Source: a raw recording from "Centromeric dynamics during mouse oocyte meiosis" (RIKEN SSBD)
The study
The authors film live mouse oocytes in meiosis by confocal microscopy to follow SUMO, PIAS ligases, Sgo2 and PP2A at centromeres, and centromeric cohesion.

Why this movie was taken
It is one of a collection of recordings of oocytes expressing tagged SUMO2 or SUMO3, in a conjugatable (gg) or non-conjugatable (ga) form, or UBC9, the SUMO-conjugating enzyme. Going by the folder name, this oocyte expresses the ga form of SUMO3, which presumably serves as a comparison for the gg form. It is one of two recordings in its session, probably consecutive parts. Green is tagged SUMO3; magenta is not named for this set and is probably H2B-mCherry (chromosomes). Each frame is a maximum projection of 10 planes 2.7 µm apart, so depth is lost. There are 112 frames, about 6.62 min apart, from 0 to 734.4 min; 7 are missing and black. The field is 30 µm wide (0.085 µm per pixel). The meiotic stage at the start is not recorded, and no treatment is stated. Jumps of the whole field are probably re-centring by the microscope. Images are smoothed, with fixed contrast per channel, so a weak channel can show mostly background; bleaching is uncorrected.

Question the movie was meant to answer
Where is non-conjugatable SUMO3 in the oocyte relative to the chromosomes, and does its distribution or level change over time?

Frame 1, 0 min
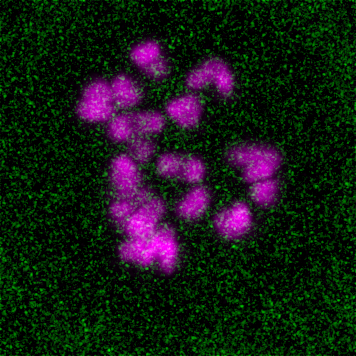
A mouse oocyte is in meiosis, probably early prometaphase I. Its chromosomes, marked by what is probably H2B-mCherry, are compact and mostly separate, about 2 to 4 µm across, and scattered over roughly 17 by 20 µm. Some are bent or two-lobed, as expected of bivalents, which are homologue pairs held by crossovers and arm cohesion. There is no sign of a metaphase plate, so the spindle has probably not yet aligned them, although the projection hides depth and merges overlapping bivalents.

In mouse oocytes generally, the spindle assembles around the chromosomes over several hours, homologues part at anaphase I when separase cuts arm cohesin, and Sgo2–PP2A spares centromeric cohesin until meiosis II. SUMO normally joins its targets through a C-terminal diglycine, using UBC9 and ligases such as PIAS. The ga form should be unable to conjugate, so it tests whether localisation requires conjugation; non-covalent binding through SUMO-interacting motifs could still place it.

At this point SUMO3ga is weak. Most of it is diffuse in the cytoplasm, sparser between and around the chromosomes than farther out. Over the chromosomes, however, its mean signal is about a quarter higher than in the 2 µm beside them, a small but real excess without convincing centromeric foci. Leftover nuclear protein or non-covalent binding could account for it.

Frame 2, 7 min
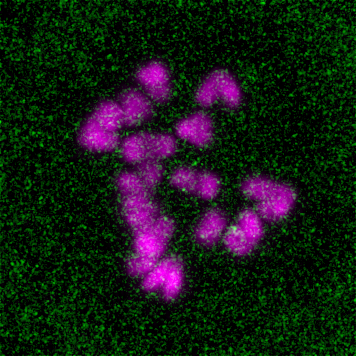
The chromosomes are still unaligned, in keeping with early prometaphase I. Most of them moved together by about 2 µm, which could be drift of the oocyte or stage as easily as movement of the chromosome group, so it is not evidence of spindle forces. Beyond that shared shift, some bivalents changed orientation and spacing by roughly a micrometre: the group on one flank turned, and a neighbouring compact bivalent now shows two distinct lobes. Unstable early microtubule attachments would probably cause such jostling, although rotation in a projection can also reveal a lobe that was hidden. The bent bivalent stays bent and none has separated, so homologues appear still linked.

SUMO3ga remains weak, with the same faint excess of about a fifth over the chromosomes. One small bright patch at the edge of the newly two-lobed bivalent stands far above every other fluctuation in the field, so it is probably a real local accumulation and not speckle. Centromeres are not marked, so it could be a SUMO-rich particle beside the chromosome as easily as binding to it.

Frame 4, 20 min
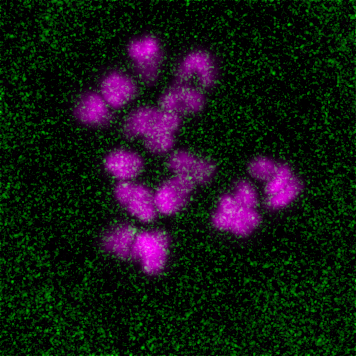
The bivalents continue to rearrange individually without congressing, in keeping with prometaphase I before stable biorientation. Most of them again moved together by about 2 µm, which could be drift, but the group on one flank lagged behind and so ended up farther from the rest. A single bivalent joined that group, moving 2 to 3 µm relative to the others over 13 minutes. On the opposite side, an overlapping chain resolved into distinct compact bodies. Microtubules pushing on arms or making short-lived kinetochore attachments would probably produce such divergent movements, although tilting of the whole set could contribute. The two rounded bodies now lying apart are more likely neighbouring bivalents than parted homologues. The set still spans about 19 by 20 µm, with no plate forming.

SUMO3ga still lies faintly over the chromosomes, at a level about a quarter above the cytoplasm beside them. The bright patch seen at 7 min has gone from its bivalent within 13 minutes, and a single compact spot now sits beside a different one. Spots that are isolated and short-lived do not look like a stable pool at every centromere; mobile SUMO-containing particles or brief binding would fit better.

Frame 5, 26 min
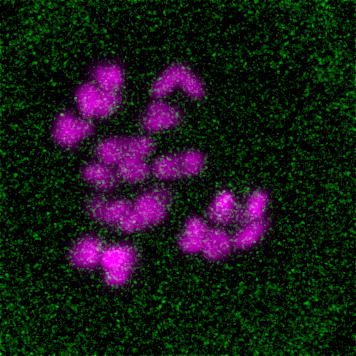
The bivalents are still repositioning one by one in prometaphase I, and none has clearly biorientated. Beyond another shared shift of about 2 µm, which could be drift, several moved 1 to 2 µm relative to their neighbours in under 7 minutes, in different directions. The outermost body closed on a nearby pair until they overlapped, a central cluster moved toward the middle of the set, and a two-lobed bivalent pulled clear of the one beside it. Short-lived microtubule attachments and pushing on arms would explain such uncoordinated moves better than a single spindle axis.

The bent bivalent now shows two well-spread arms joined at the apex, so its homologues remain linked; it may have opened or just turned to face us. The flank group resolved into about four bodies, probably lobes of two or three bivalents seen after rotation rather than separated homologues.

SUMO3ga stays weak, still about a fifth higher over the chromosomes than beside them, and no focus lasts on any chromosome.

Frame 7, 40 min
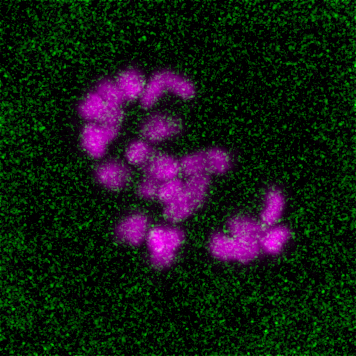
The bivalents are still in prometaphase I, but part of the set has drawn together without forming a plate. From the bent bivalent to the bright bivalent at the opposite end, the distance falls from about 16 to 13 µm, nearly all in the last 7 minutes, as those ends slide sideways in opposite directions. A lower central cluster closes on the two-lobed bivalent until they overlap, and the outer group now touches the bent one.

Microtubules gathering chromosomes as a spindle organises could produce this. However, the set narrows from about 18 to 14 µm in one direction while its long dimension stays near 21 µm, so a shear or turn of the set explains the change at least as well as true gathering, and tilting would foreshorten it further. The bent bivalent changes shape yet its arms stay joined, so its homologues still appear linked.

SUMO3ga remains close to background, with no clear centromeric foci even as chromosomes crowd. Its slight excess over chromatin is still detectable but smaller, about 10 to 15% at 33 to 40 min.

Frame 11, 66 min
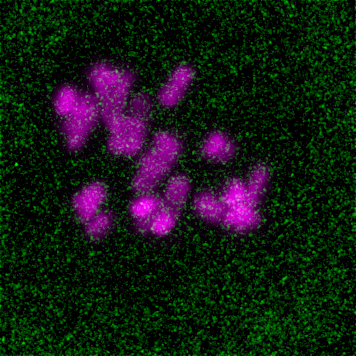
The bivalents keep making individual excursions in prometaphase I, and the gathering suggested at 40 min has not persisted. In the flank group, one bivalent moved several micrometres outward, so that the set measured about 23 µm along its longest dimension at 53 min, and then reversed within 7 minutes. By now it overlaps its former neighbours, and the set spans about 18 by 15 µm without a plate. Capture, loss and recapture by microtubules would probably produce such a reversal, because shared drift cannot explain a change in distance from neighbours.

Meanwhile the central cluster opened: a rod-like bivalent and a compact one moved to its margin and now stand apart, while two bodies on the opposite side came together. Several bivalents now look elongated along a similar diagonal, which might hint at tension along an emerging spindle axis, but overlap and rotation could mimic this. Nothing shows homologues parting.

SUMO3ga has nearly lost its early excess over chromatin, now below 10% and within noise, while it stays sparser around the chromosomes than farther out. The H2B signal has hardly changed over this time, so overlap of the two signals is unlikely to explain the loss; release of a small bound pool or mixing of nuclear protein into the cytoplasm could. No stable foci form.

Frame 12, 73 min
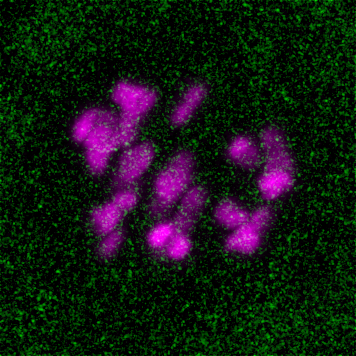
The bivalents are still in prometaphase I, and one in the flank group has again broken away. Beyond a shared shift of about 2 µm, which could be drift, it moved roughly 3 µm from the neighbours it overlapped at 66 min and drew nearer the compact bivalent, leaving at least two bodies behind. A move that large in under 7 minutes suggests microtubule-driven transport on an attachment that is not yet stable, after the similar excursion and reversal seen earlier.

Elsewhere, several bivalents, including the rod-like one and those in the centre, remain elongated along nearly the same diagonal. This persistence modestly strengthens the idea of an emerging spindle axis, with homologous kinetochores perhaps pulled toward opposite sides, but the bodies remain scattered over about 19 by 15 µm without a plate. A lobe newly visible on another cluster could reflect rotation, and no homologues have clearly parted.

SUMO3ga remains weak and diffuse, with no centromeric foci on the elongated bivalents.

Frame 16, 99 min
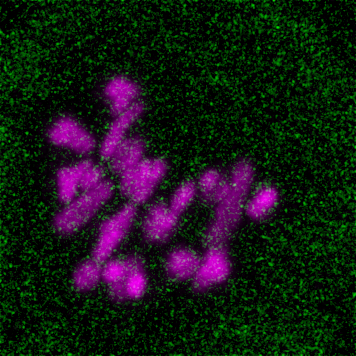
The bivalents are still in prometaphase I, but more of them now look stretched along a shared axis. A central one has become a tapered spindle shape about 5 µm long, roughly parallel to the diagonal noted at 66 and 73 min, and a long body in the flank group lies along it too. Because this direction has outlasted repeated rearrangements, opposing pulls on homologous kinetochores within an elongating spindle are now more plausible. Biorientation is far from complete, however: some outer bivalents lie across that axis, the set spans about 19 by 19 µm, and there is no plate. The longest body, about 7 µm, may be two overlapping bivalents.

Attachments probably keep changing. The rod-like bivalent moved from the margin into the central cluster, and the bright flank body pulled away and partly returned. The bright two-lobed bivalent briefly looked round before its lobes reappeared, more likely by turning than by homologues parting and rejoining.

SUMO3ga remains diffuse and sparser around the chromosomes, without lasting foci on the stretched bivalents.

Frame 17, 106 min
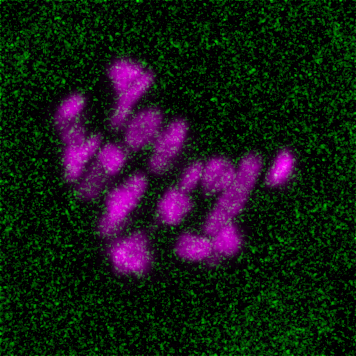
The bivalents are still in prometaphase I, and more are coming to lie along the shared axis. Beyond a common shift of a little over 2 µm, which could be drift, the outer bivalent that lay across that axis at 99 min now lies roughly along it, and the bright flank bivalent looks more elongated the same way. The central cluster has also loosened by about 1 µm, revealing an elongated body with this orientation beside the tapered one. Kinetochore pulls toward opposite poles would probably produce this parallel stretching, so the spindle axis gains support, although turning in depth can mimic reorientation.

Alignment along the axis is not congression: the set still spans about 20 by 18 µm without a plate. A round body beside the bright two-lobed bivalent is no longer separate, and the two lobes have merged into one rounded mass, probably through overlap and turning.

SUMO3ga remains weak and diffuse, without clear enrichment on the aligned bivalents.

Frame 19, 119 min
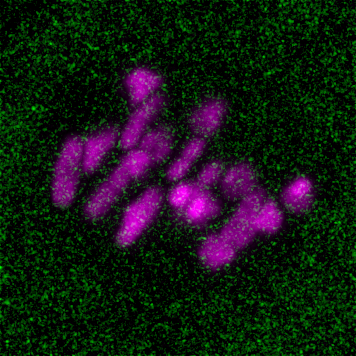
Most bivalents now look stretched in parallel, which probably means that both homologous kinetochores are being pulled, toward opposite poles of one spindle: late prometaphase I, with biorientation spreading. Beyond a shared shift of 1 to 2 µm, which could be drift, the entangled flank group on one side has resolved into slender, nearly parallel rods, and the rod-like body near the centre looks narrower. The longest, about 6 µm, is probably two bivalents end to end.

Congression may also be starting. The rounded bivalent that lay outermost at one end has left that position, while two bright lobes have appeared beside a central body. If they are the same bivalent, it travelled roughly 6 µm inward in 13 minutes, but the missing time point makes identity uncertain. The set is now wider across the inferred spindle axis (about 20 µm) than along it, yet still staggered, so there is no plate.

The paired lobes could be one bivalent seen partly end-on, not parted homologues. SUMO3ga stays weak and diffuse, unenriched on the stretched bivalents or their tips.

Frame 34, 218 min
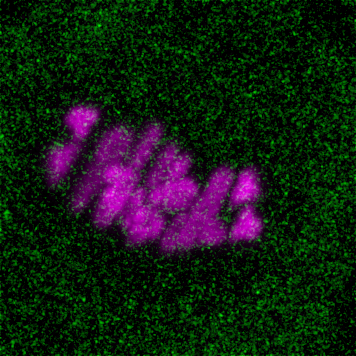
The bivalents have congressed into a loose, broad band, so the oocyte is moving from late prometaphase I toward metaphase I. Along the inferred spindle axis the set shortens from about 13–15 to 9–10 µm by 185 min, most of it after 150 min, while staying about 19 µm wide across it. Its members remain parallel, as expected when opposite poles pull on linked homologues and plus-end motors or polar ejection forces push chromosomes toward the equator.

The last clear straggler was isolated until 152 min and joined one end of the band between 159 and 172 min. Alignment is still dynamic: the band widens again to about 12–14 µm at 199–205 min as rounded bodies project toward the poles, then narrows. At each end of the band, two bodies lie 3–4 µm apart. When they can be separated at 199–205 min, single end bodies carry about 6–7% of the H2B signal, more than the 5% that one of 20 bivalents would average and well above the 2.5% of a lone homologue. They are therefore probably neighbouring bivalents and not parted homologues.

SUMO3ga stays diffuse, sparser around the band and without centromeric foci, so alignment brings no visible recruitment.

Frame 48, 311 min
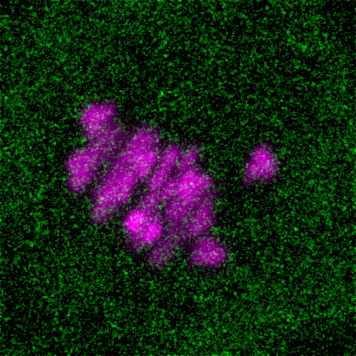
Most bivalents remain held near the spindle equator in metaphase I-like alignment, but a chromosome body at one end of the band has moved toward one pole. It and the body it was paired with stayed about 3–5 µm apart until 278 min, then reached about 7 µm at 298 and 8–9 µm now, roughly along the spindle axis. The displaced body alone carries about 6–7% of the H2B signal, about what a whole bivalent should have (20 bivalents average 5% each) and too much for an average single homologue. It is therefore probably an intact bivalent that has lost balanced attachment, and the other body its neighbour, although crowding in the projection makes such shares approximate.

The pair at the opposite end fluctuates between about 3 and 6 µm without lasting separation, and one of its members also has a bivalent's share of H2B. The band narrows across the axis by about 2 µm as its members pack together, while most parallel rods stay in place, so this is not anaphase. A bright doublet persists near the opposite poleward edge, perhaps a bivalent seen nearly end-on.

SUMO3ga remains diffuse and sparser around the band, without recruitment to the displaced body. Its cytoplasmic level is still low but slightly higher than at 218 min.

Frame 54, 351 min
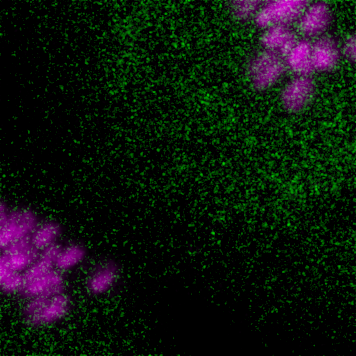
The oocyte has gone through anaphase I: the homologues have parted, probably because separase cut arm cohesin. The band is still intact at 331 min, opens along the spindle axis at 337 min, and forms two sets about 18–20 µm apart by 344 min. They are now nearly 30 µm apart, both cut off by the field edge, so pulling toward the poles is probably followed by spindle elongation.

The displaced body approached the band before anaphase and apparently became a two-lobed rod parallel to the others at 337 min. At 344 min each set carries one outlying body on that same side. Each has a little over 2% of the H2B signal, where the displaced body had 6–7%, and the two are nearly equal. This is what an intact bivalent that biorientated late and then split would give, and it supports the reading at 311 min.

SUMO3ga remains in the cytoplasm between the sets, without centromeric or midzone enrichment. Its signal falls to black on both flanks of one set, probably cell-free space beside a furrow cutting off the first polar body, rather than loss of the protein.

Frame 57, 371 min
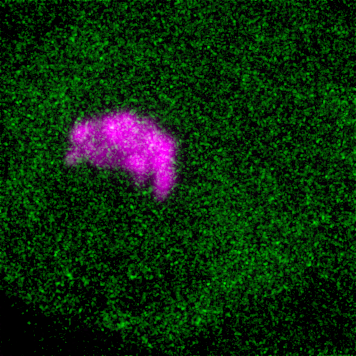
The oocyte is finishing cytokinesis I as the chromosomes still in view cluster, as in telophase I. At 357 min a SUMO3ga-free strip crosses the region on the side facing the lost sister set, with cytoplasm beyond it. The furrow has therefore probably cut most of the way between oocyte and polar body, although a narrow midbody bridge could escape detection. The field also jumped, so the other set's disappearance is not movement.

The remaining set is probably the oocyte's, since its cytoplasm nearly fills the field, but a polar body cannot be ruled out. Its separate bodies merge by 364 min into a crescent, about 9 by 5 µm at 371 min, with a brighter H2B signal. Bundling near the pole would pack them this way, though viewing angle contributes. The crescent's ends trail toward the furrow, and SUMO3ga is sparse in its hollow, perhaps where spindle remnants exclude cytoplasm.

SUMO3ga looks denser in this cytoplasm, which may reflect the new field position. Speckle over chromatin does not exceed the surrounding level, so recruitment remains undemonstrated.

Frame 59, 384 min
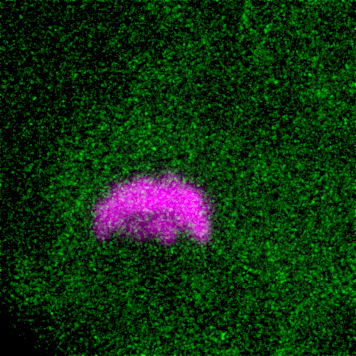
The chromosome set is packing into one cap, in keeping with late telophase I. The bodies and ragged projections still visible at 371 min blend into a smooth dome about 10 by 6 µm, with a bright outer arc and dimmer chromatin in its hollow. This could be a curved sheet or ring of chromosomes around a spindle pole seen obliquely, so the dimmer part may be thinner rather than less condensed. The dome also rotates gradually until its trailing ends are level; spindle remnants could be turning it, but the whole oocyte could be turning too.

The set shifts by 5 to 6 µm in the field, but its distance from the cell-free space shrinks by only about 1 µm, so most of that shift is the field and not movement toward the furrow. Mouse oocytes generally go from meiosis I to II without rebuilding a nucleus; here no individual chromosomes or new plate can be resolved.

SUMO3ga remains cytoplasmic. It is densest right beside the dome's convex face and somewhat lower over the dome and on its hollow side, so the protein is not excluded from the whole chromatin border; spindle remnants in the hollow may displace it there. The speckle over the dome forms no discrete foci, so compaction brings no demonstrable recruitment.

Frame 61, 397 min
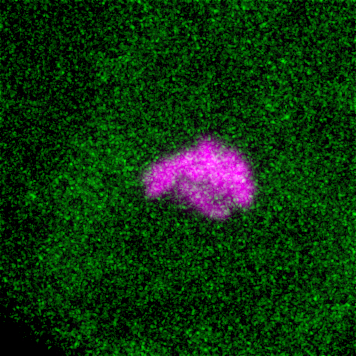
The chromosome set is shifting and reshaping as one mass, in keeping with the passage from telophase I toward meiosis II. It moves 4 to 5 µm away from the cell-free space at the nearby cell edge. That edge barely moves, so a simple shift of the field is unlikely. Spindle remnants or cytoplasmic flow may be carrying the chromosomes, though rolling of the oocyte could also change their distance from the edge.

The smooth cap becomes lopsided: one arm stands out as a narrower projection, while the dimmer chromatin in the hollow extends as a lobe beyond the arms, deepening the set from about 6 to 7 µm. A curved sheet or ring of chromosomes tilting in depth would explain this best. Early loosening as a meiosis II spindle forms is possible, but no individual chromosomes are resolved.

SUMO3ga remains cytoplasmic, at nearly the same level over the chromatin, at its border and in the surrounding cytoplasm. An isolated bright speck at one end is not evidence of centromeric recruitment.

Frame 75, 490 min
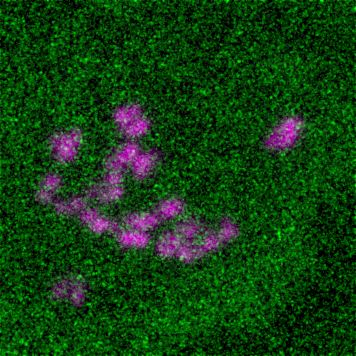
The oocyte has entered meiosis II and is probably in prometaphase II: the packed chromosomes have come apart into individual bodies, with no sign of a nucleus re-forming. The mass is still whole at 410 min and lobed by 430. Two bodies are free by 443 min, released on the side where the dimmer chromatin extended at 397, so that lobe was probably early loosening and not only the tilt I favoured. The rest disperses unevenly until, at 476 min, the bodies span about 27 by 20 µm. A growing meiosis II spindle probably pushes and pulls them apart. This spread, within cytoplasm filling the field, makes the oocyte likelier than the polar body.

Many bodies are two-lobed and 2–3 µm long, as expected of dyads whose sister chromatids stay joined by protected centromeric cohesin. Most now form a ragged arc about 17 µm across, perhaps gathering early, but outliers remain 6–10 µm away and there is no plate.

SUMO3ga stays diffuse, somewhat sparser around the chromosomes, and unenriched on the newly resolved dyads.

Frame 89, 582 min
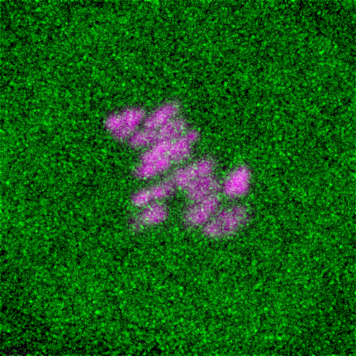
The oocyte is progressing through prometaphase II toward metaphase II: its dyads have congressed into a loose, slanted band. Gathering is fastest at first, with no outlier left far from the set by 503 min, although the individual routes cannot be traced. From about 523 min the dyads increasingly share one orientation, and between 549 and 582 min the broad array narrows into a band about 14 µm long, mostly 6–8 µm deep.

Many dyads are now rods 3–4 µm long lying across the band, as expected if sister kinetochores are pulled toward opposite poles while centromeric cohesion resists. Cohesion itself is not visible, but no set of sisters has parted. Alignment is incomplete: at one end two dyads lie toward one pole and a bright one toward the other, so attachments are probably still being corrected.

SUMO3ga is accumulating in the cytoplasm: its displayed level climbs almost steadily, by about 45% since 490 min, over the chromosomes and around them alike. A steady climb through changing chromosome arrangements suggests continued synthesis or fluorophore maturation more than changed depth. The sparse zone that surrounded the meiosis I chromosomes is hardly present here, at most 5% below the cytoplasm farther out, and no centromeric foci form.

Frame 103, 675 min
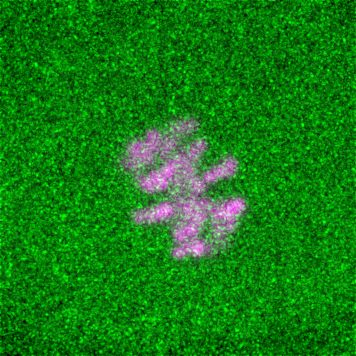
The oocyte is holding its dyads near the equator of the meiosis II spindle, in a loose, metaphase II-like alignment that is still being corrected. The bright dyad lying toward one pole joins the band by 595 min. On the opposite side, one of the two outlying dyads appears to join by 615 min, while the other makes and loses contact with the band, touching it at 622 and 635, apart at 629 and 642, and touching again from 662 min. The band, however, becomes shorter and more ragged, about 12 by 10 µm, with rods about 3 µm long projecting from both faces. Dyads may be oscillating along the spindle, as the repeated contact suggests, but a disc of chromosomes turning in depth would also widen the band and blur its centre.

No sister set has parted, consistent with sustained centromeric cohesion. Mouse oocytes generally arrest at metaphase II until fertilisation, but 90 minutes cannot establish arrest.

SUMO3ga keeps rising in the cytoplasm, by about 35–40% on the display scale since 582 min, and no sparse zone around the dyads remains. More speckle overlies chromatin, but it is no brighter than its surroundings beyond noise and forms no foci; overlying cytoplasm may explain it better than recruitment.

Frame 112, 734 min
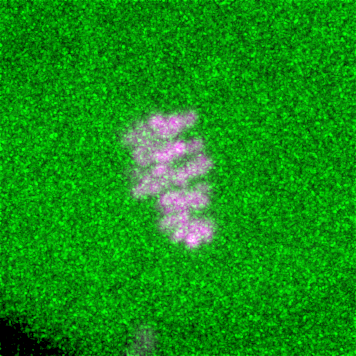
The oocyte is tightening its dyads into a plate, now more convincingly metaphase II, but not in one step. At 695 min a gap splits the ragged band and a rod projects from one face; by 708–715 the set is compact and the rod mostly drawn in, while a body bulging from the opposite face settles against the band. At 721 min a gap and a projection on the same face return before the band closes again. The set is now about 12 µm long and mostly 6–7 µm deep, with parallel rods across it. Repeated in-and-out movement suits dyads oscillating on the spindle while attachments are adjusted, although turning of the plate in depth could contribute. No sister set has parted, as expected while centromeric cohesion holds, but arrest remains unproven.

A faint H2B body appears at the field margin from about 701, near the cell edge now entering view. A similar body touched the margin on this side at 529–536 min, when the dyads were already gathered together, so it is probably first polar body chromatin and not a dyad newly lost from the plate, though this is not certain.

SUMO3ga continues its steady rise in the cytoplasm, probably from continued expression or fluorophore maturation. Its signal over the dyads is at most about 5% above the adjacent cytoplasm, within the variation of the field, and has no discrete foci, so through both meiotic alignments this form shows no demonstrable centromeric enrichment.

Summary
The mouse oocyte completed meiosis I and built a metaphase II-like plate, dividing its chromosomes by remaking microtubule attachments and, presumably, releasing cohesin in steps. From 0 to about 106 min, bivalents, marked by what is probably H2B, moved individually in prometaphase I. They became stretched in parallel, probably by opposing pulls on homologous kinetochores, and by about 185–218 min formed a loose band. At about 311 min one body, with a whole bivalent's share of H2B, had strayed poleward; it then returned. Homologues parted at 337–344 min, probably after separase cut arm cohesin, and a furrow appeared to cut off the first polar body by about 357 min.

The remaining set packed into a cap (371–397 min), then loosened from about 430 min without visible nuclear re-formation and dispersed by 476 min. Dyads gathered by 582 min and tightened into a plate by 734 min, after individual corrections. No sister sets parted, consistent with protected centromeric cohesion, although neither cohesion nor spindle was labelled. Metaphase II arrest is not proven.

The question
The movie answers this partly. SUMO3ga is mostly diffuse in the cytoplasm and forms no lasting centromeric foci in either division. At the start it also lies faintly over the chromosomes, 20–30% above the cytoplasm beside them; this excess fades to nothing by about 100 min, and two other SUMO3ga oocytes also start with an excess that later declines. Isolated bright spots at 7 and 20 min did not persist. A sparse zone surrounds the chromosomes through meiosis I, strongest at about 100–265 min. It largely disappears around anaphase, returns only weakly near 496–516 min and is gone by 675 min.

The cytoplasmic signal is low and nearly flat for about two hours, rises slightly by 200 min, roughly doubles by 400 min and more than doubles again by 734 min, despite any bleaching. The other recordings, including a conjugatable SUMO3gg oocyte still in meiosis I, also rise late, so continued expression or fluorophore maturation is more likely than a meiotic event or changed depth. In that gg oocyte many foci appear on the chromosomes from about 575 min, where the same test finds none here at 523–734 min. This suggests that stable foci need conjugation, but the oocytes differ in stage and level, and the gg foci are also absent early, when its signal is weak. Small centromeric pools could be hidden here too.

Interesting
1. A chromosome body lay 8–9 µm from its neighbour at 311 min, yet the band opened at 337 min. It carried 6–7% of the H2B signal, and two equal bodies of about 2% lay outlying after anaphase, so an intact bivalent probably lost and regained biorientation shortly before anaphase. Confidence is moderate, because crowding distorts such shares. Kinetochore and Mad2 markers with faster 3D imaging would test re-attachment and checkpoint response.

2. The compact set dispersed to about 27 by 20 µm by 476 min before dyads congressed. Another SUMO3ga oocyte also went from a compact set to scattered chromosomes and back to a band, at about 602–655 min. The meiosis II spindle may therefore search for attachments anew instead of inheriting an aligned set. The dispersal is clear, its cause is not. Tubulin imaging, with oocytes lacking SUMO3ga as controls, would show whether spindle growth drives it and whether the construct alters it.

3. The SUMO3ga-sparse zone was much stronger around the meiosis I spindle region than in meiosis II. The first spindle may exclude more cytoplasm, or more cytoplasm may overlie the smaller second one near the cell edge. Confidence is low. Single-plane imaging with an inert fluorescent protein and tubulin would separate these possibilities.

